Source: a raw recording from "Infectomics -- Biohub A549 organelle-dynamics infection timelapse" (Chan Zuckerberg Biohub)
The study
The archive collects live A549 human lung adenocarcinoma cells carrying fluorescent reporters, filmed in 3D over time on Mantis, a combined label-free and light-sheet microscope, with and without flavivirus infection. For this marker there are 16 Zika fields (MOI 5, well B4) and 4 uninfected fields (well A4). Fields of one well can overlap, so they are not independent replicates.

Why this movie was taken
It is one Zika field (MOI 5) of that set, not chosen for what it shows. Left panel, fluorescence: green is G3BP1, a cytosolic protein that gathers in stress granules; magenta is pAL17, a viral infection reporter. From general knowledge, not the record, sensors of this kind are anchored in the endoplasmic reticulum until the viral protease cuts them. Right panel: label-free phase of the same field, one plane. 67 frames, 30 min apart, 3 to 36 h after infection (taking the archive's clock as the first frame); 0.227 µm per pixel. Fluorescence is a projection that may not span the cells' whole depth, at gamma 0.7 and fixed contrast; the brightest parts can saturate. Bleaching, drift and focus are uncorrected. Virus was added before filming began.

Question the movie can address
Do the distribution and brightness of G3BP1 and of the reporter, and the cells' appearance in phase, change over this period, and if so when and in which cells?

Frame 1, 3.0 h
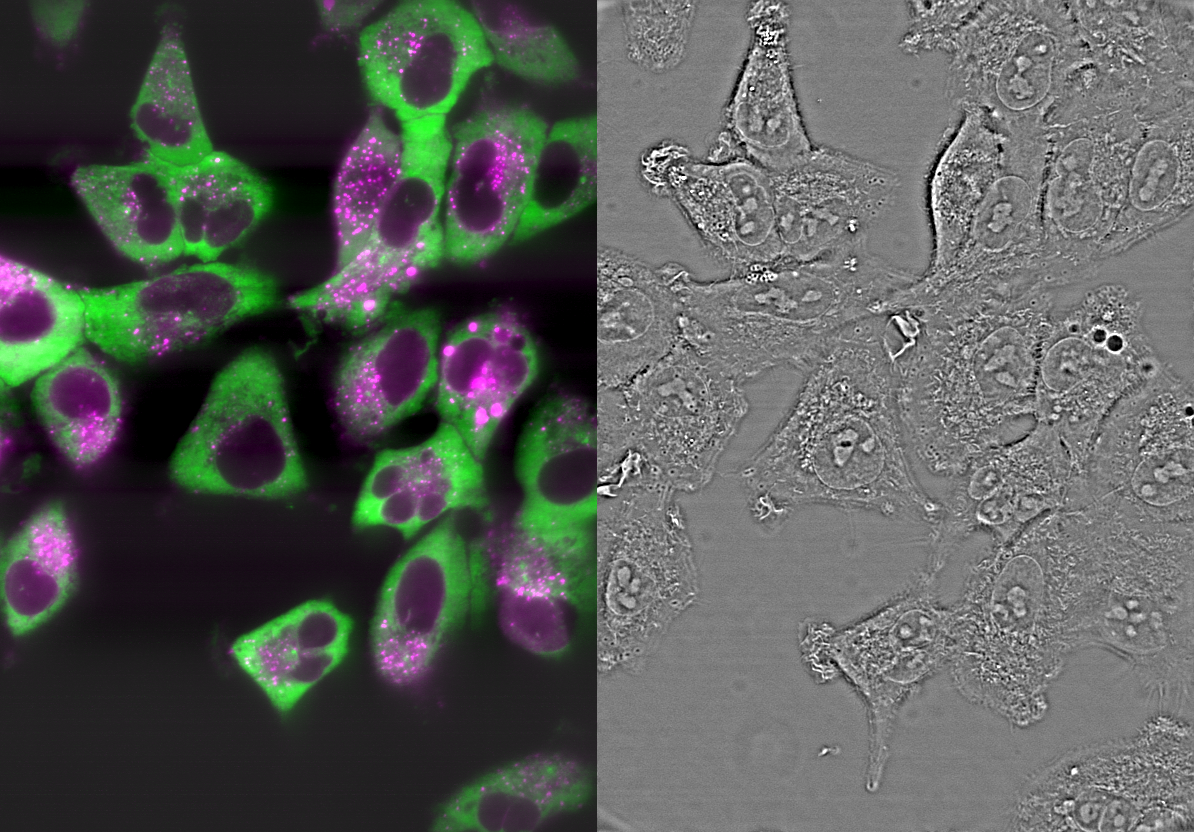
These A549 lung epithelial cells have taken a high dose of Zika virus, and the movie asks how their translation-stress machinery behaves as infection proceeds. G3BP1 is an RNA-binding protein that normally stays dispersed in the cytosol. When translation initiation stalls, it can condense with untranslated mRNA into stress granules, which flaviviruses are known from other work to suppress or divert. Zika replicates on ER membranes, where its NS2B-NS3 protease cuts the viral polyprotein; a protease sensor such as pAL17 would be expected to leave the ER once cut.

At 3 h the cells look unstressed by this measure: G3BP1 fills the cytoplasm smoothly, is excluded from nuclei, and forms no evident granules, though its level differs between cells. pAL17 is mostly in puncta, often clustered beside the nucleus, and varies from sparse specks to large bright bodies in one cell. Nuclei carry only a faint signal, which could be background. The puncta are probably reporter held in endosomes, lysosomes or aggregates, so they cannot yet be read as infection; little viral protease is expected this early. In phase, cells are spread and attached, with intact nuclear outlines and distinct nucleoli. Several have lobed or multiple nuclei, plausibly the line's own irregularity rather than a viral effect.

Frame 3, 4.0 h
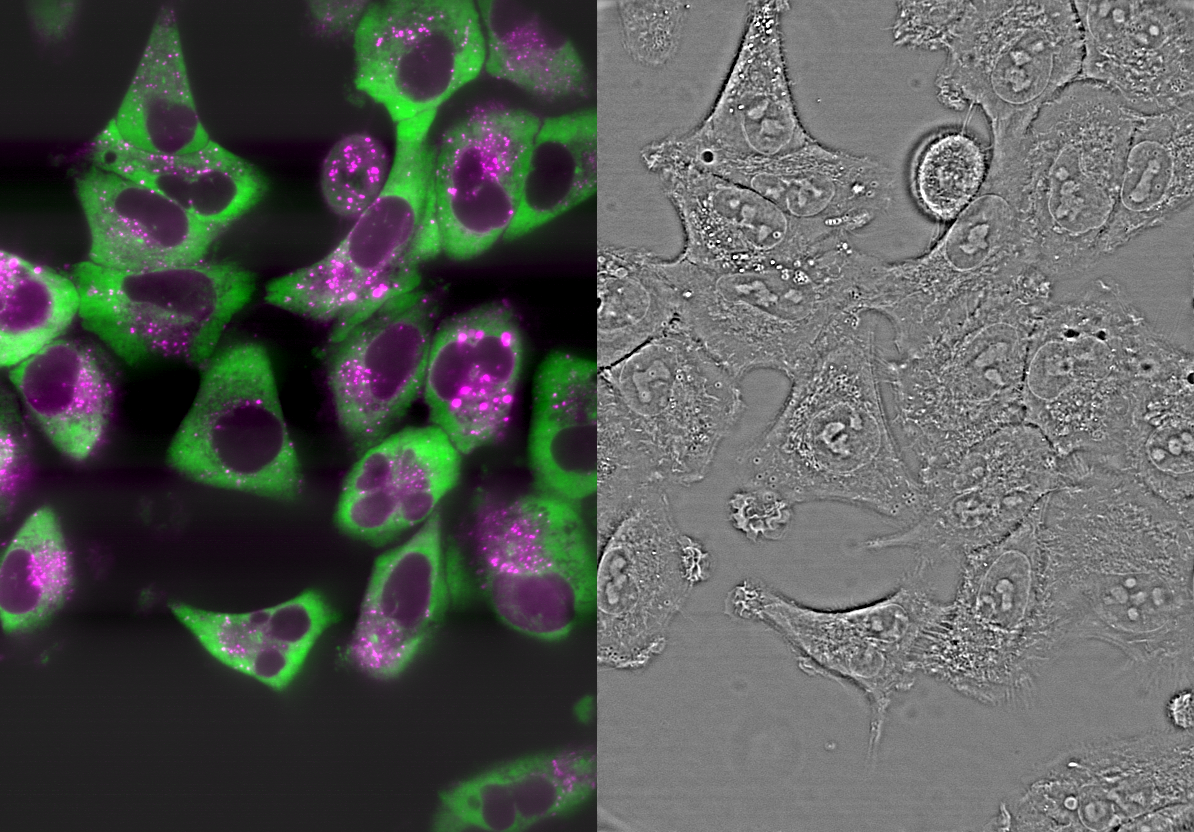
One cell rounds up while its neighbours stay unstressed. The spindle-shaped cell with little G3BP1 narrows by 3.5 h, then within half an hour pulls in to a sphere, still tethered by thin strands that look like retraction fibres. Its pAL17 puncta now lie around a small dark centre, and phase no longer resolves a nuclear outline. This is most likely mitotic rounding, in which the actomyosin cortex tightens and adhesions are released, with organelles excluded from the chromosome and spindle region. No chromosomes are resolved, so detachment or early death remains possible until it divides or fails to.

Elsewhere G3BP1 stays diffuse and outside nuclei, so there is no sign of stress granule assembly. pAL17 puncta shift position within cells, as mobile vesicles would, without a clear rise in nuclear signal that might suggest reporter release. Cells keep crawling and remodelling their edges, so at 4 h the culture shows ordinary epithelial behaviour rather than visible infection damage.

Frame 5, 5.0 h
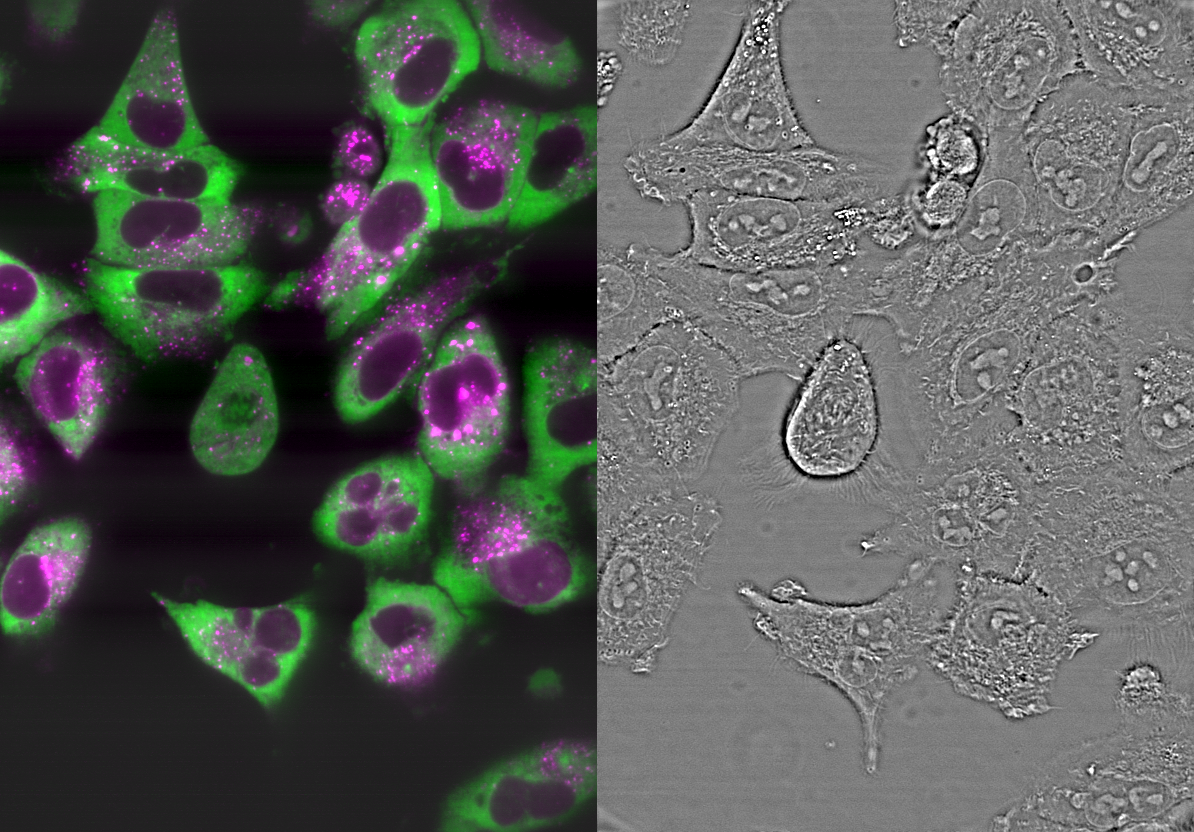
Cell division continues in this culture two hours into filming. The cell that rounded earlier stays spherical at 4.5 h, then by 5 h has become two adjoining bodies of similar size, each carrying pAL17 puncta. This supports mitotic rounding and suggests cytokinesis with vesicles shared between daughters. Their surfaces are lumpy, as often seen in late division, but no daughter nuclei are resolved, so apoptotic fragmentation is not fully excluded.

The triangular cell with few pAL17 puncta enters mitosis more clearly. Its nucleoli and nuclear outline fade in phase by 4.5 h while G3BP1 is still excluded from the nucleus, so the envelope still acts as a barrier. By 5 h the cell has rounded to a teardrop amid retraction fibres, and G3BP1 has entered the former nuclear space around a small irregular dark patch, probably condensed chromosomes. Its dimmer G3BP1 probably reflects mixing into that space and the taller shape, not protein loss.

Other cells show neither stress granules nor a clear pAL17 shift.

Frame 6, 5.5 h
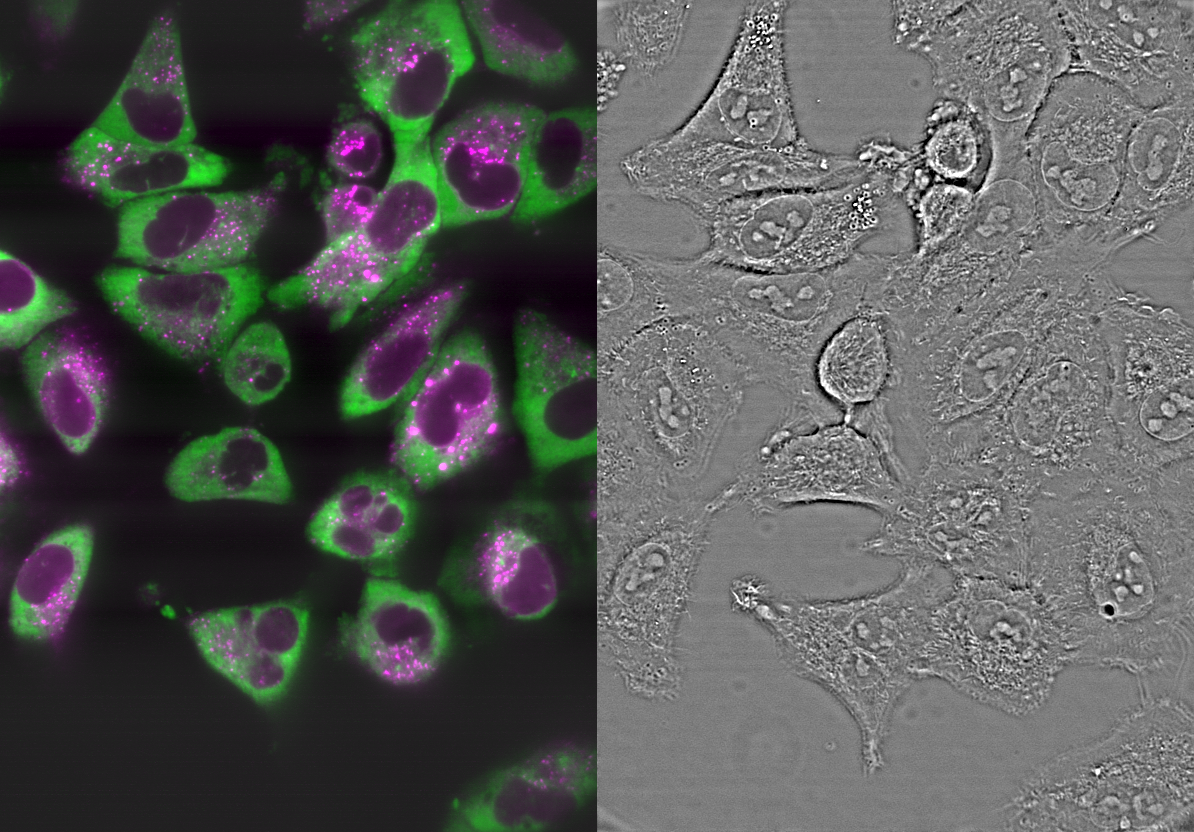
The mitotic cell has divided between 5 and 5.5 h, going from a single teardrop to two daughters still joined by a thin strand in phase, probably the intercellular bridge left after the cleavage furrow closed. G3BP1 is again shut out of an irregular dark nucleus in each daughter, so the nuclear envelope has probably resealed around the chromosomes and regained its barrier. The lower daughter is already flattening while the upper stays rounded, and both inherited a few pAL17 puncta.

The first pair now supports division too: each body has a smooth, dark nucleus-like area beside clustered pAL17 puncta, and the lower one is spreading against its neighbour. Apoptotic fragmentation is less likely, although the upper cell still blebs.

In the cell with the large perinuclear pAL17 cluster, peripheral G3BP1 dims while the central signal remains, plausibly because its margins thinned. No stress granules or clear pAL17 release appear elsewhere.

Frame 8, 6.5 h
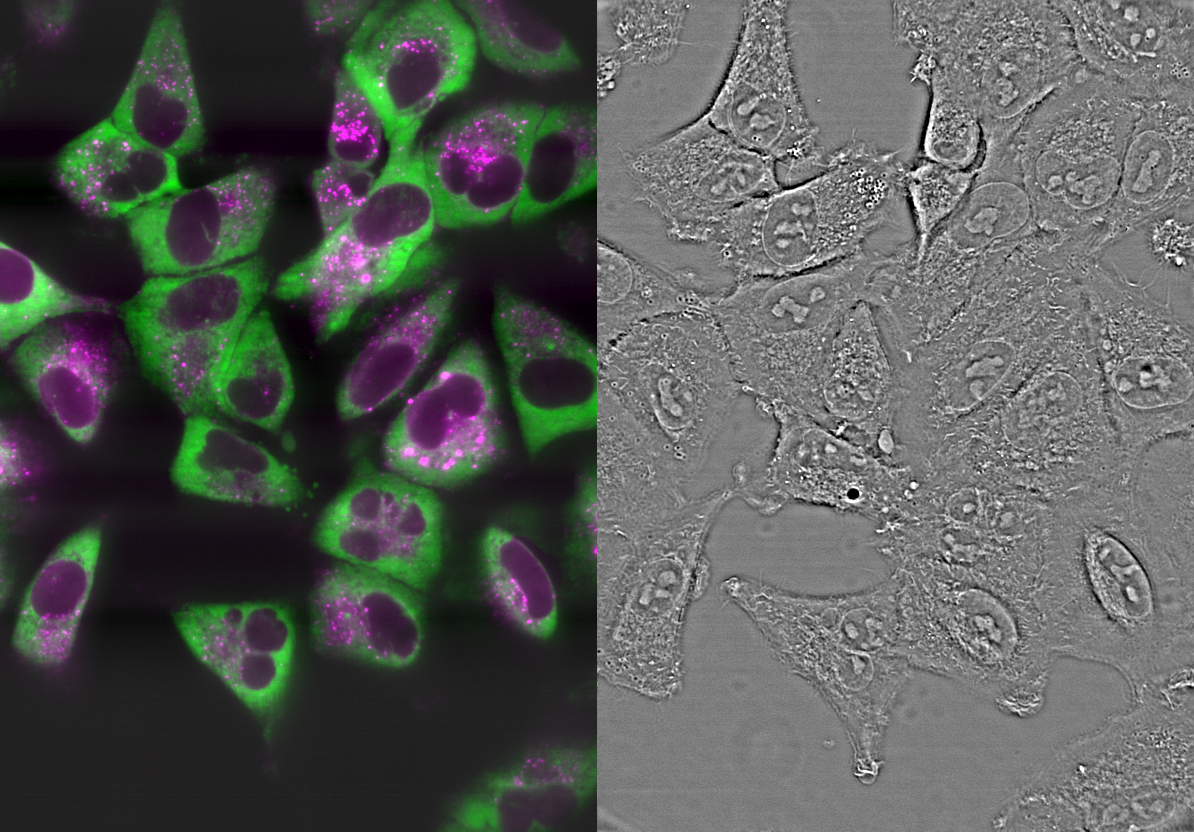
Both recent divisions now end in respreading daughter cells. In the second pair, the compact nuclei enlarge while still excluding G3BP1, and phase shows nucleoli again by 6.5 h, as expected when chromosomes decondense and rRNA transcription resumes. The lower daughter is ringed at 6 h by small G3BP1-containing bodies that match round protrusions in phase. Most are gone by 6.5 h, with a few left along one edge. They lie at or beyond the cell margin, so they are probably cytosol-filled blebs or shed fragments from respreading rather than stress granules. The first pair has lost its blebs and elongated, each cell with a clear nucleus, which makes apoptosis unlikely.

The cell with the large perinuclear pAL17 cluster draws into a narrow spindle between 6 and 6.5 h, and its G3BP1 brightens, probably because the cytosol is now thicker. The earlier marginal dimming therefore fits a thin, spread periphery before retraction, whose cause is unclear. Elsewhere, G3BP1 remains diffuse and pAL17 punctate, with no clear infection response.

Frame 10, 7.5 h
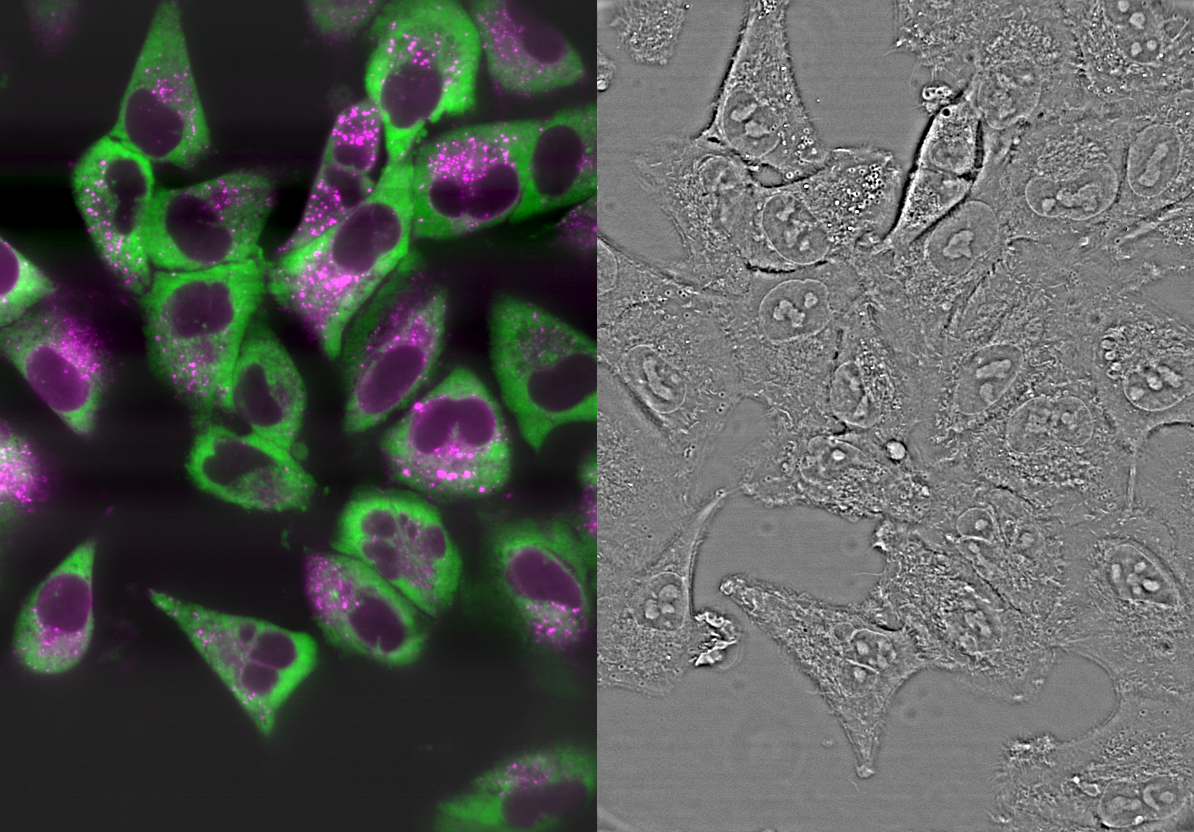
These cells are still crawling, contracting and respreading rather than mounting a visible stress response: G3BP1 stays diffuse and outside nuclei through 7.5 h. The narrow, retracted spindle-shaped cell near the free space relaxes over the hour. Its dark phase rim fades by 7 h, and it broadens by 7.5 h with an intact nucleus and nucleoli. Its rounding was therefore reversible, which argues against early death.

The first daughter pair remains compact and closely apposed while the lower cell lengthens along its neighbour. Their pAL17 puncta, tightly clustered at 6.5 h, become more dispersed, as vesicles might when the cytoplasm is remodelled after division, though focus could contribute. The second pair holds its spread shape with clear nuclei.

In one neighbouring cell, a thin line crossing the nucleus persists, probably an envelope fold containing cytosol. Nuclear pAL17 shows no convincing rise, so reporter cleavage is not yet evident; the puncta's movement alone is not evidence of infection.

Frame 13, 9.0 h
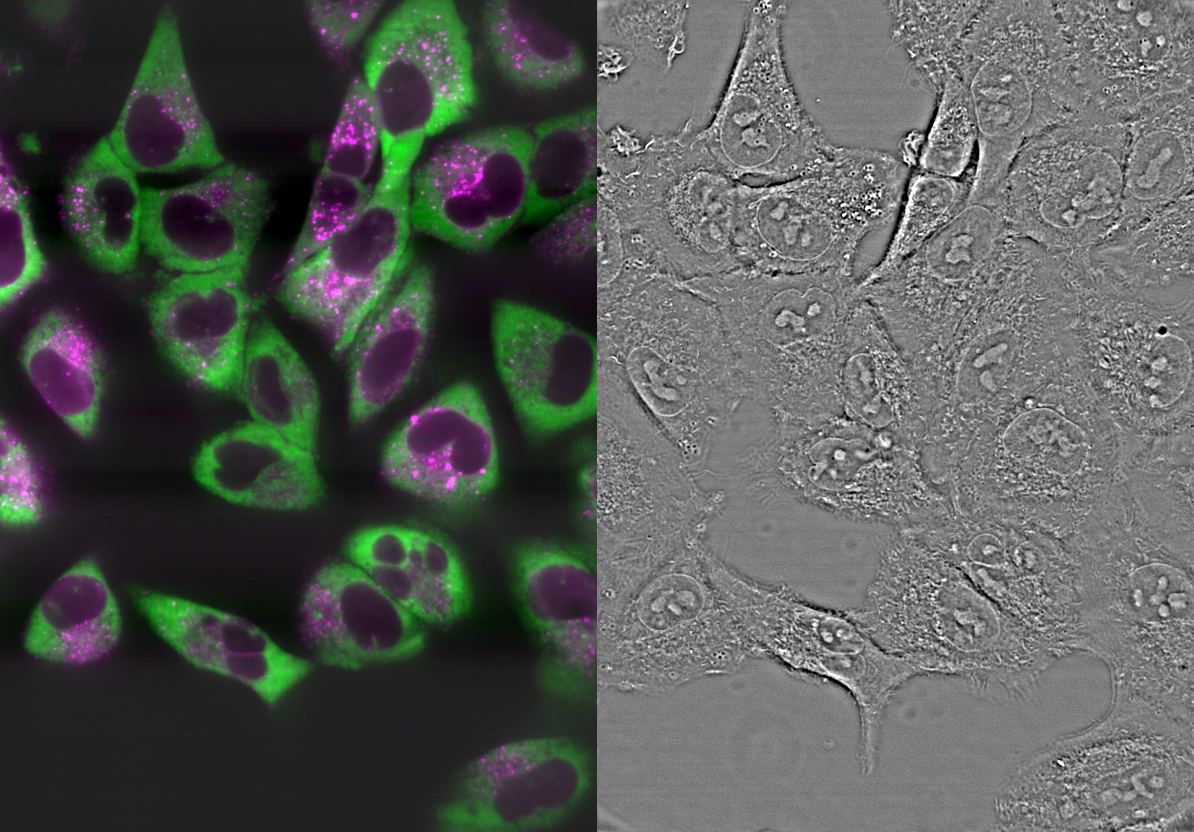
The cells are still behaving as a motile epithelium, with no visible translation-stress response by 9 h. A tapered cell on the far side of the free space from the one that had retracted now changes shape in turn: its narrow tail is gone by 8 h as the body broadens, and by 8.5 h its thin margin reaches the triangular multilobed cell. That neighbour narrows while one tip is left as a long tether in phase, as when an adhesion holds while the body is pulled in. The two now appear joined along the gap's lower edge, probably by new contact.

The first daughter pair remains compact and attached. In the upper cell with abundant perinuclear pAL17, the puncta gather into a tight cluster at 9 h, plausibly vesicles drawn to the microtubule-organising centre.

G3BP1 stays diffuse. One cell holds a small focus within its juxtanuclear pAL17 cluster, perhaps a local accumulation around the centrosome; a lone focus is not a stress-granule response. Nuclear pAL17 differs between cells but does not clearly rise, and stays below the cytoplasmic level.

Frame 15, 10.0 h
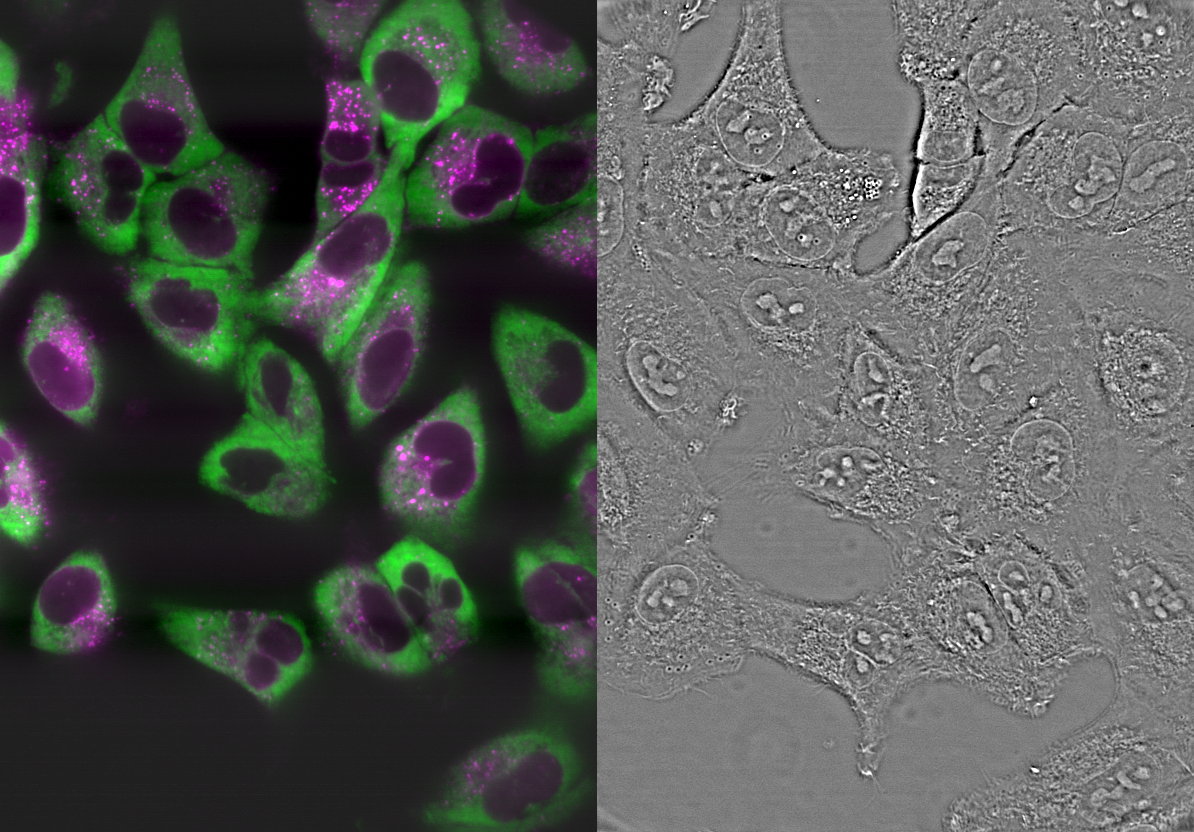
The infected culture is still remodelling its shape and contacts without a translation-stress response: G3BP1 remains diffuse and outside nuclei at 10 h, and nuclear pAL17 shows no convincing rise. The first daughter pair pulls in its long lower tail and becomes a compact stack, with both nuclei against the shared boundary and pAL17 puncta at the outer ends. This mirror arrangement probably reflects confinement at their contact and a shared polarity, with vesicles placed away from the nuclei.

The multilobed cell beside the free space broadens as its dark phase rim fades, and its nuclear lobes spread apart. Its tether shortens to a ruffled tip, fitting partial retraction while the end stays adherent. In the central group, a G3BP1-containing protrusion reaches the neighbouring pAL17-rich cell by 10 h, a probable new contact.

The tight pAL17 cluster noted at 9 h loosens into separate puncta, so that gathering was transient and more like vesicle trafficking than irreversible aggregation.

